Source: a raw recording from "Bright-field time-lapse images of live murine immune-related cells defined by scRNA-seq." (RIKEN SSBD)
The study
The depositors filmed single live mouse cells in bright field (Nikon Ti2-E, 20x objective), then isolated each with an automated cell picker and assigned its type by single-cell RNA sequencing. One set covers three cell lines (T cell, leukemia, hematopoietic progenitor); the other covers primary peripheral blood mononuclear cells (CD4+ T, CD8+ T and B cells).

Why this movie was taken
It is one of many recordings in a collection pairing live images with sequencing-defined cell types, and was not chosen for any event. It shows one primary CD4+ T cell; any other cell in view would be of unknown type. Greyscale is optical contrast in one focal plane and depends on focus; there is no reporter. There are 30 frames, 1 min apart, 0 to 29 min. The field is 32 x 32 µm, enlarged 4x (bicubic) from 0.32 to 0.08 µm per pixel without gaining real detail, with fixed contrast and no frames dropped or averaged. The crop appears re-centred on the cell (inferred), so travel across the dish cannot be read. No treatment, stimulus or control is recorded; medium, temperature and substrate are unknown.

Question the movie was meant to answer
What do the outline, shape and internal contrast of this cell look like over 29 min, and do they change?

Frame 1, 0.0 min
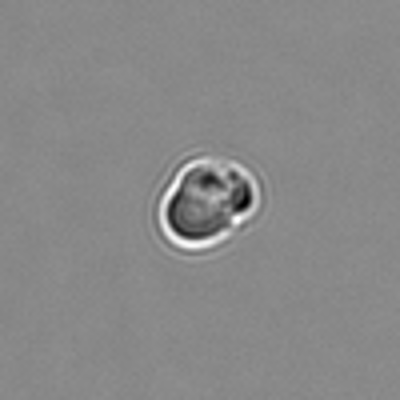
This mouse CD4+ T cell is a small lymphocyte whose nucleus normally fills most of its volume, leaving a thin shell of cytoplasm for the mitochondria, centrosome and vesicles. In other work, resting T cells in suspension are nearly round, held so by cortical actin and myosin tension. Polarised ones push actin-rich protrusions forward, carry the nucleus behind them and contract a rear uropod, and can reshape within a minute or so. With no stimulus recorded, the film asks only whether this cell holds its form or remodels it over 29 min. Contrast here is refractive, so no organelle is identified directly.

At the start the cell is already asymmetric, roughly 8 µm long. A broad, smooth, fairly even body, probably holding the nucleus, joins a smaller lobe with patchier contrast, probably cytoplasm crowded with organelles or membrane folds. The outline pinches in sharply on one flank where the two meet and dips gently on the other, as expected if the cortex is under uneven tension. The margin is sharp around the body but fades over a short stretch of the lobe's end, beside a small dark spot, where the cytoplasm may be thinner or lie out of focus. Nothing leaks or spreads there, so the cell gives no sign of rupture. One frame cannot tell whether the lobe is a leading protrusion, a uropod, a bleb or a fixed deformation, or even a closely attached second cell or fragment; its behaviour over the coming minutes should help.

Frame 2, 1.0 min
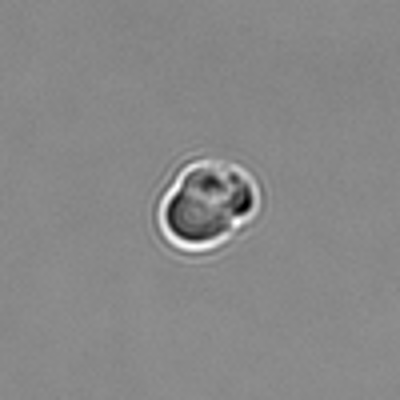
The cell largely holds its two-part form over this minute, with the lobe keeping its size and its place beside the body. The waist between them may be tightening slightly: the gentler dip is a little more angular and the body beyond it a little rounder, while the sharp pinch on the opposite flank persists. Slow cortical contraction around the waist could do this, but so could a small tilt or focus change, so one step does not establish it.

The dark patches in and beside the lobe keep nearly the same arrangement, so the contents are not being visibly reshuffled at this timescale. In other cells, blebs typically swell within tens of seconds and retract over a minute or two, so a lobe this steady is less likely to be a single short-lived bleb. A stable protrusion, a uropod, a fixed deformation or an attached second body all remain possible.

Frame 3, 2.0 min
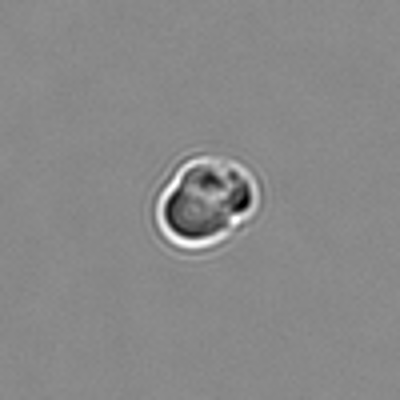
The cell holds its two-part shape for a second minute. Body and lobe keep their proportions, the sharp pinch stays at the same junction, and the dark patches in the lobe keep their positions relative to one another. The gentler dip on the opposite flank is no deeper and perhaps slightly flatter, so the waist tightening suggested at 1 min has not continued and was probably a small fluctuation in cortex or focus.

A constriction that neither closes nor relaxes suggests that tension in the cortex is roughly balanced by the resistance of the cytoplasm and the probable nucleus, though a passive, fixed deformation would look the same. In other work, crawling T cells often reshape their front within a minute, so the unchanged lobe margin makes an actively advancing protrusion less likely here. A quiet uropod, a lasting deformation or an attached second body still fit.

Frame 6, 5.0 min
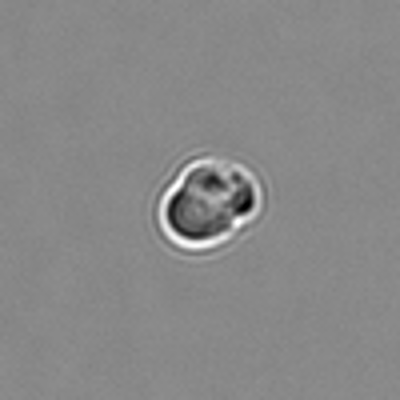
The cell keeps its two-part form through 5 min, but the sharp pinch relaxes slightly: the body's flank beside it moves outward by about 0.1 µm and the pinch becomes about a third shallower. The gentle dip and the lobe's margin barely change, and the dark patches in the lobe stay in register with the body. A small local loss of cortical tension, or slow filling of the wedge between body and lobe, could do this, though a slight tilt could contribute. A short-lived bleb or an actively advancing front now looks still less likely, and a loosely attached second body would probably have shifted or rolled by now. A quiet uropod, a fixed deformation or a firmly attached body still fit.

The cell's long axis hardly turns either. A freely suspended cell this small should rotate noticeably over several minutes through thermal motion alone, so this one is probably held by contact with the dish, whether by weak adhesion or simply by having settled.

The body's contents beside the sharp pinch look slightly more mottled at the end. Small organelles or membrane folds shifting there, or the same outward movement of the flank, could explain this, but so could a slight focus drift.

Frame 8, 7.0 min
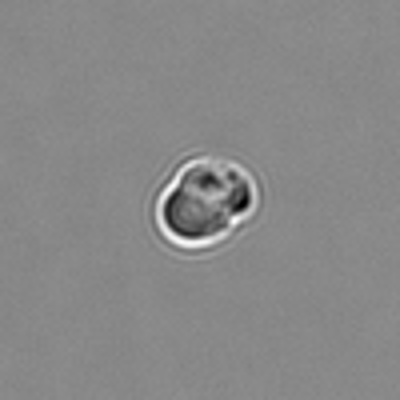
The cell keeps its two-part form through 7 min, but its interior is changing slightly next to the sharp pinch. There, the mottling first noted at 5 min becomes more distinct at each step and now includes a small dark spot just on the body side. Small organelles or vesicles moving within the thin cytoplasm, or a local membrane fold, could produce this. The lobe's dark patches and the outer rim look nearly the same, which makes a whole-cell focus drift a less complete explanation, though a slight tilt could still contribute because the faint central detail of the body has also softened.

The pinch is no deeper, and the shallowing of the first 5 min has not continued, so the cell gives no sign of cutting off the lobe. If the spot is an organelle, the cytoplasm is still mobile inside a cortex that has stopped yielding, which would fit a quiet, living cell. Slow passive settling of the contents cannot be excluded.

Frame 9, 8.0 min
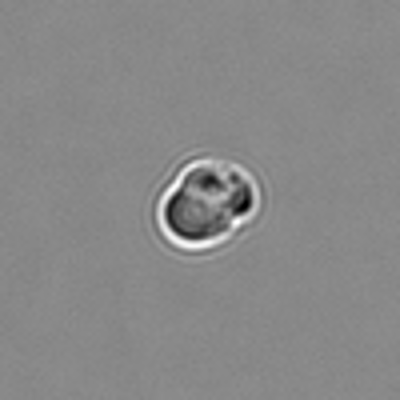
The cell holds its shape for another minute, and its contents keep their layout. The small dark spot beside the sharp pinch stays on the body side, so it is a lasting feature and not a one-frame flicker. It has not clearly moved relative to the pinch or the lobe's patches, so there is no sign of it being carried along a microtubule track, which in other cells can move vesicles micrometres within seconds. A slowly drifting or tethered organelle, or a membrane fold, fits better.

The faint detail at the centre of the body, which had softened at 7 min, is slightly clearer again, so that softening was probably a small focus or tilt fluctuation. The lobe's patches change slightly in shape, but no more than such a fluctuation could explain. The cortex still neither tightens nor relaxes the waist, and this minute does not separate a quiet uropod from a fixed deformation or a firmly attached body.

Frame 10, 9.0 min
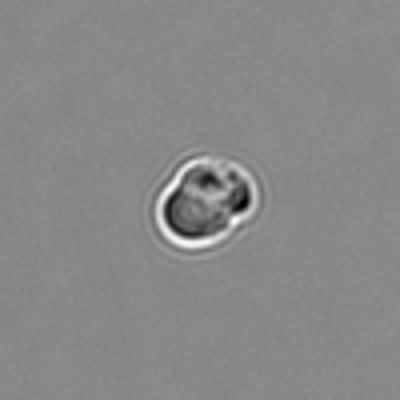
The cell stays quiet through this minute: body and lobe move together as one rigid unit by a fraction of a micrometre, with no visible change in outline. That small joint displacement could be residual drift or re-centring of the crop, so it is not evidence of crawling. The cortex neither deepens the sharp pinch nor fills in the gentler dip.

Inside, the lobe's dark patches keep their spacing. The small spot on the body side of the pinch remains in place but looks slightly softer, within the flicker seen between earlier frames. Two minutes without clear displacement favour a tethered or confined organelle, or a membrane fold, over steady directed transport, although brief back-and-forth movement between frames would be missed. This also weakens the spot as evidence for mobile cytoplasm, so the film still cannot tell a resting living cell from a passively stable one.

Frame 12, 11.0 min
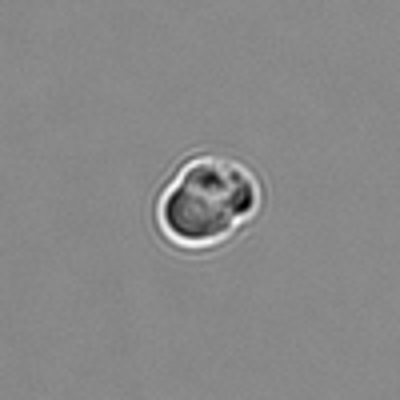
The cell does not visibly remodel between 9 and 11 min. Body and lobe again shift together by a fraction of a micrometre, with the waist, the sharp pinch and the long axis unchanged, so this is probably drift or re-centring and not crawling.

The small spot on the body side of the pinch is a little crisper again, so its softening at 9 min was flicker. It has now kept its place relative to the pinch and the lobe's patches for about four minutes. A free submicrometre vesicle in fluid cytoplasm would probably have wandered visibly in that time, which favours a tethered or tightly confined organelle, or a membrane fold.

The faint rings at the centre of the body follow its rounded outline, so they may come from the body refracting light as a lens and are weak evidence for a nucleolus or other nuclear structure. Steady form alone still does not show whether the cortex is actively holding this shape.

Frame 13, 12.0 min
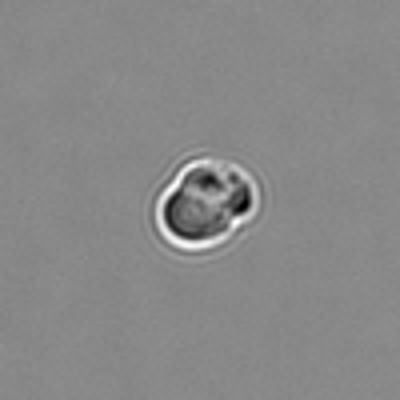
The cell stays quiet for another minute, keeping its outline, its waist and the layout of its contents. Body and lobe again shift together by a fraction of a micrometre, which is most simply drift or re-centring.

The spot on the body side of the sharp pinch is slightly darker but has not moved relative to the pinch or the lobe's patches, so it still looks tethered or confined. The change in darkness is close to the earlier flicker.

The projected area is within about 2% of its starting value, hardly more than its frame-to-frame scatter, and there are no new blebs. In other work, dying lymphocytes often shrink and bleb during apoptosis, or swell and lose their sharp edge as the membrane fails; neither course is clear here, so gross membrane failure is unlikely. This does not make the cell a typical resting T cell, however. Other CD4+, CD8+ and B cells in the same collection change their outline or internal texture from one minute to the next, partly by rolling or shifting focus, whereas this cell's contents stay almost superimposable. In Jurkat T cells, vesicles move less once ATP is depleted (PMC7514293), so a cell with low metabolic activity, or one already dead and mechanically stable, fits at least as well as a healthy one at rest.

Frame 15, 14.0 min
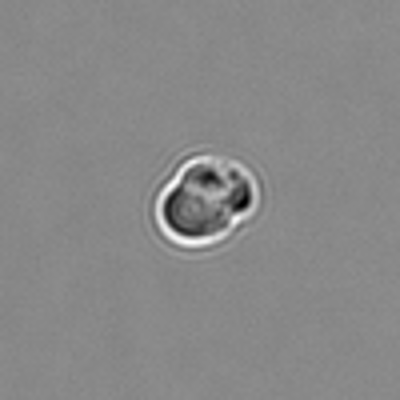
The cell keeps its two-lobed form through 14 min, with no measurable change in the waist, the long axis or the projected size. Body and lobe hold still to 13 min, then shift together by about 0.3 µm. That is roughly one original camera pixel, so re-centring of the crop explains it better than a crawling step.

The persistence itself is informative. In other living cells, cortical actin turns over within about a minute, so a uniformly tensed, fluid cortex should pull a dented cell round again. If this cell is alive, something probably sustains the asymmetry: uneven myosin tension, a lobed or stiff nucleus, a microtubule or vimentin scaffold, or adhesion to the dish. A firmly attached second body or a fixed cell would also stay this shape.

The spot near the sharp pinch and the lobe's dark patches stay in register, with only slight softening of the spot, so there is still no sign of directed transport.

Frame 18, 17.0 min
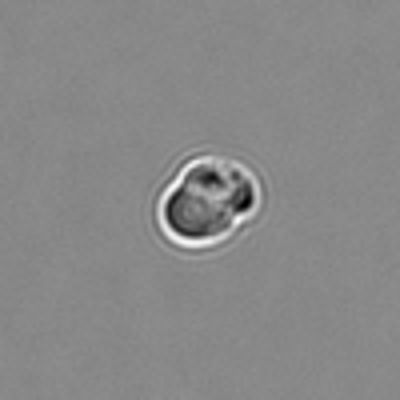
The cell remains quiet from 14 to 17 min: its outline, waist and internal pattern are unchanged over these minutes, and body and lobe shift together by only about 0.1 µm per minute, well under one original camera pixel, so there is no sign of crawling. The spot beside the sharp pinch and the lobe's dark patches keep their relative places, with changes in darkness no larger than earlier flicker.

This longer stillness sharpens the case for attachment. The long axis has turned by only about 4° in 17 min, and the cell still shows the same internal pattern, so it has not visibly rolled either. Thermal motion in a watery medium should turn a free cell this size by tens of degrees within a few minutes. The 5 min note allowed that settling alone might hold it, but that now looks insufficient, because a merely settled cell could still swivel. Adhesion to the dish is more likely, though a viscous or gel-like medium could also restrain it. Adhesion need not be active, so this does not establish viability.

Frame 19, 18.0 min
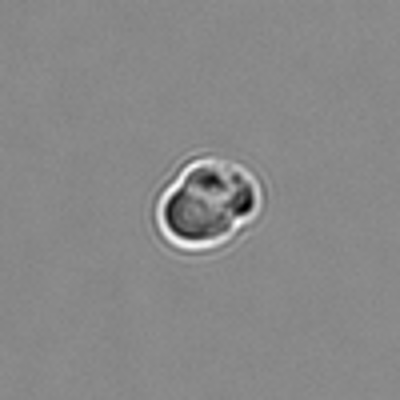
The cell stays quiet through this minute. Its outline, waist and long axis are unchanged, and body and lobe shift together by no more than about one original camera pixel, so re-centring explains the shift better than crawling.

The spot on the body side of the sharp pinch is a little softer, and the lobe's dark patches differ slightly in shape, but both changes are within earlier flicker. The separate small dark spot near the lobe's outer margin also keeps its distance from the larger patches. Contents on both sides of the waist are therefore staying put at one-minute sampling, as expected if organelles are wedged between the probable nucleus and the cortex or held by the cytoskeleton. Fixed membrane folds, or a cell no longer active, would look the same, so this minute adds duration but does not separate those readings.

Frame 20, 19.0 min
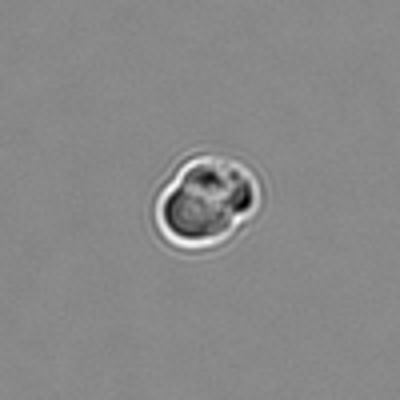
The cell does not visibly remodel over this minute. Body, lobe and waist keep their form, and the whole cell shifts together by less than one original camera pixel, so drift or re-centring is still the simplest explanation.

The spot on the body side of the sharp pinch is slightly crisper again, reversing its softening at 18 min without changing place. The patch just across the pinch in the lobe also looks a little more compact, but its distances to the spot and to the small dark spot near the lobe's margin are unchanged. This back-and-forth in sharpness fits a confined organelle or membrane fold moving slightly in and out of the focal plane, or small focus changes, better than contents being carried through the cytoplasm. It leaves open whether the cell is actively maintaining this form or is passively stable.

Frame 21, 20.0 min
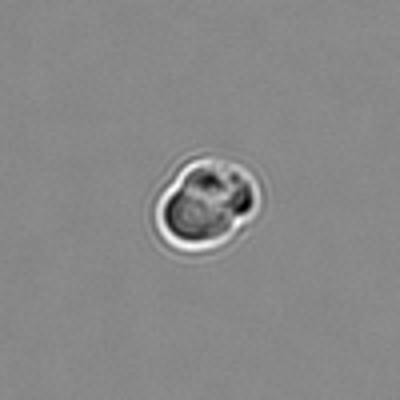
The cell shows no abrupt remodelling in this minute, but set against the first frame it is slowly enlarging. Its projected area is now roughly 3-4% above the start, and the distances between its internal features have grown by a similar proportion in length, about 2%, while the brightness and width of the rim have hardly changed. That makes a simple focus drift a less complete explanation. Slow water uptake, flattening onto the dish or a gradual tilt could all do this, and the film cannot separate them. Body and lobe shift together by about 0.2 µm, less than one original camera pixel, with the long axis unchanged, so re-centring or drift explains that better than crawling.

The faint rings in the body are slightly clearer, while the spot beside the pinch is a little softer. Neither has changed place within the cell, and the lobe's dark patches keep their relative layout. A small focus shift could sharpen one depth of the cell while blurring another, so these opposite changes do not indicate that the probable nucleus or the cytoplasm is reorganising. The contents are being carried outward with the cell rather than rearranged.

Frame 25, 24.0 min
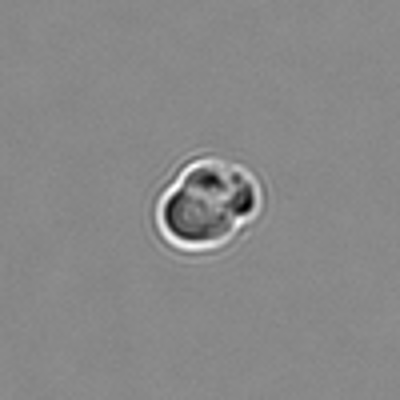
The cell keeps its two-part form from 20 to 24 min, but the lobe's outer margin is changing. Beside the small dark spot near that margin, the rim was almost flat and diffuse at 20 min. From about 22 min it begins to turn inward, and by 24 min it is a shallow notch of about 0.1 µm, with a dimmer rim beside the spot. Local cortical contraction or a deepening membrane fold could do this, dividing the lobe's edge into two shallow bulges. The marginal spot itself does not change, but the spot beside the sharp pinch darkens over the same minutes, so a small focus shift or tilt could contribute.

The slow enlargement also continues: the projected area is now about 5% above the start. The lobe's rim, the body's far end and the flank beside the sharp pinch have moved out by 0.1-0.2 µm, while the gently dipped flank has stayed put. The notch may therefore be partly a spot where the margin is held back as its neighbours bulge outward. The long axis holds, the larger patches keep their layout, and whole-cell shifts stay well below one original camera pixel. If the notch persists or deepens while the pinch spot softens again, a real change in the lobe's surface becomes more likely; if it fades, it was flicker.

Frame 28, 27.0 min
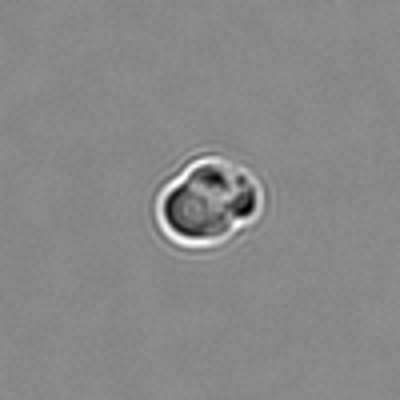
The cell stays quiet to 26 min, then turns in the plane of the dish by roughly 5-10° in the last minute, the lobe swinging toward its sharp-pinch flank. The lobe's patches, the marginal spot and the pinch spot all turn with the faint rings of the body and keep their spacing, so this is whole-cell rotation and not transport of contents. Re-centring cannot produce rotation. The long stillness followed by a small turn suggests a loose or narrow attachment that slipped, perhaps through medium flow, thermal motion or weak cortical force; the earlier case for adhesion should therefore be read as a compliant hold, not a rigid one. Body and lobe turning together also favours one cell or a firm attachment between two bodies.

The notch by the marginal spot persists while the pinch spot softens slightly, which modestly favours a real fold in the lobe's surface. A tilt accompanying the turn could look similar, and nothing here shows the rotation is active.

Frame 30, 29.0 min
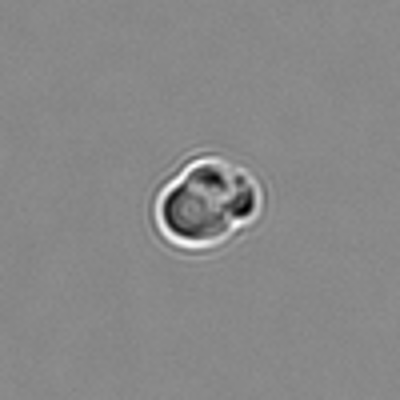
The cell settles after its small turn: from 27 to 29 min its long axis neither swings back nor keeps rotating, and body and lobe shift together by less than one original camera pixel. A brief slip to a new resting angle fits a compliant attachment better than steady drift or active turning, though two minutes is a short test.

The notch in the lobe's margin beside the marginal spot persists and is slightly deeper at 29 min, about 0.15 µm, while the pinch spot blurs. That is the pattern the 24 min note set as favouring a real, shallow fold, perhaps from local cortical tension, but tilt remains possible.

Over 29 min, then, this CD4+ T cell keeps its two-part shape and internal layout while its projected area grows slowly by about 5%, levelling off after about 25 min. It shows no sustained protrusion, blebbing or division. The enlargement could be mild swelling or flattening, with tilt or focus as weaker alternatives. The stillness is not typical of this collection: other lymphocytes filmed the same way change texture or outline every minute. A quiet lymphocyte, one with little metabolic activity and one already dead but unruptured all remain possible. Its RNA was later good enough to type it, which argues against early lysis but does not show that it was active. The lobe's identity, what holds the shape, and viability during filming remain unresolved.

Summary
A resting CD4+ T cell's shape depends on cortical actin and myosin tension acting against its cytoplasm and large nucleus. This cell, about 8 µm long, kept an asymmetric form throughout: a smooth body, probably holding the nucleus, joined across a waist to a smaller, patchier lobe.

Beneath that stability it changed slowly. The sharp pinch became about a third shallower in the first 5 min, and a spot on its body side, barely visible at the start, darkened and then stayed in place. The projected area rose gradually by about 5% to 25 min, with the internal features spreading apart in step, and then levelled off. Shifts of up to about one original camera pixel look like drift or re-centring.

From about 22 min a notch developed in the lobe's margin beside another small spot, and it is clearest at 29 min. Between 26 and 27 min the whole cell turned about 8° and then settled, as if a compliant attachment had slipped. I saw no sustained protrusion, blebbing or division. The cell was probably unruptured, but it was far more static than other lymphocytes in the collection, so whether it was resting, metabolically inactive or already dead is unproven, as is the lobe's identity.

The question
The outline is a two-part shape, pinched on one flank and gently dipped on the other, sharp around the body but faint over a short stretch of the lobe's end. Inside, the body is fairly even with faint rings, and the lobe holds dark patches. The layout is stable throughout (0, 7, 12 and 19 min), but the form is not quite constant: the pinch relaxes early, the cell enlarges slowly, the marginal notch is clear on comparing 19 and 29 min, and the cell turns at 26-27 min.

The movie answers the descriptive question clearly for overall form, but only partly for fine changes, because focus or tilt can alter contrast. It cannot say which structures make the patches. Its appearance is not representative of the three other CD4+ T cells I compared, which reshaped or changed internal texture from minute to minute.

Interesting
1. The cell stayed asymmetric for 29 min with almost superimposable contents from minute to minute, whereas five other T and B cells changed outline or texture over the same interval. Some of their change is rolling or focus, so the comparison is not purely of internal motion. A quiet uropod, a lobed nucleus, adhesion, a firmly attached second body, low ATP or death before filming could explain the stillness. I am confident of the persistence but not the cause. DNA, membrane, ATP and viability dyes would separate several of these, and blocking myosin or depolymerising actin would test active tension.

2. The projected area grew by about 5%, mainly at the lobe's rim, the body's far end and the flank beside the pinch. I am fairly sure of the trend, because the rim's brightness and width held steady, but not of whether it is swelling, flattening or tilt. Volume measurement by focus stacks or quantitative phase imaging, with controlled osmolarity, would test this. The notch that formed from about 22 min may be a real fold or a held-back stretch of margin; a membrane dye or F-actin reporter would help.

3. The cell barely turned for 26 min, then rotated once and stopped, which suggests a compliant attachment. I am fairly sure of the rotation but unsure of its cause. Interference reflection microscopy, controlled flow and a non-adhesive coating would test attachment, and faster filming with fixed cells as controls would show whether turning is passive.

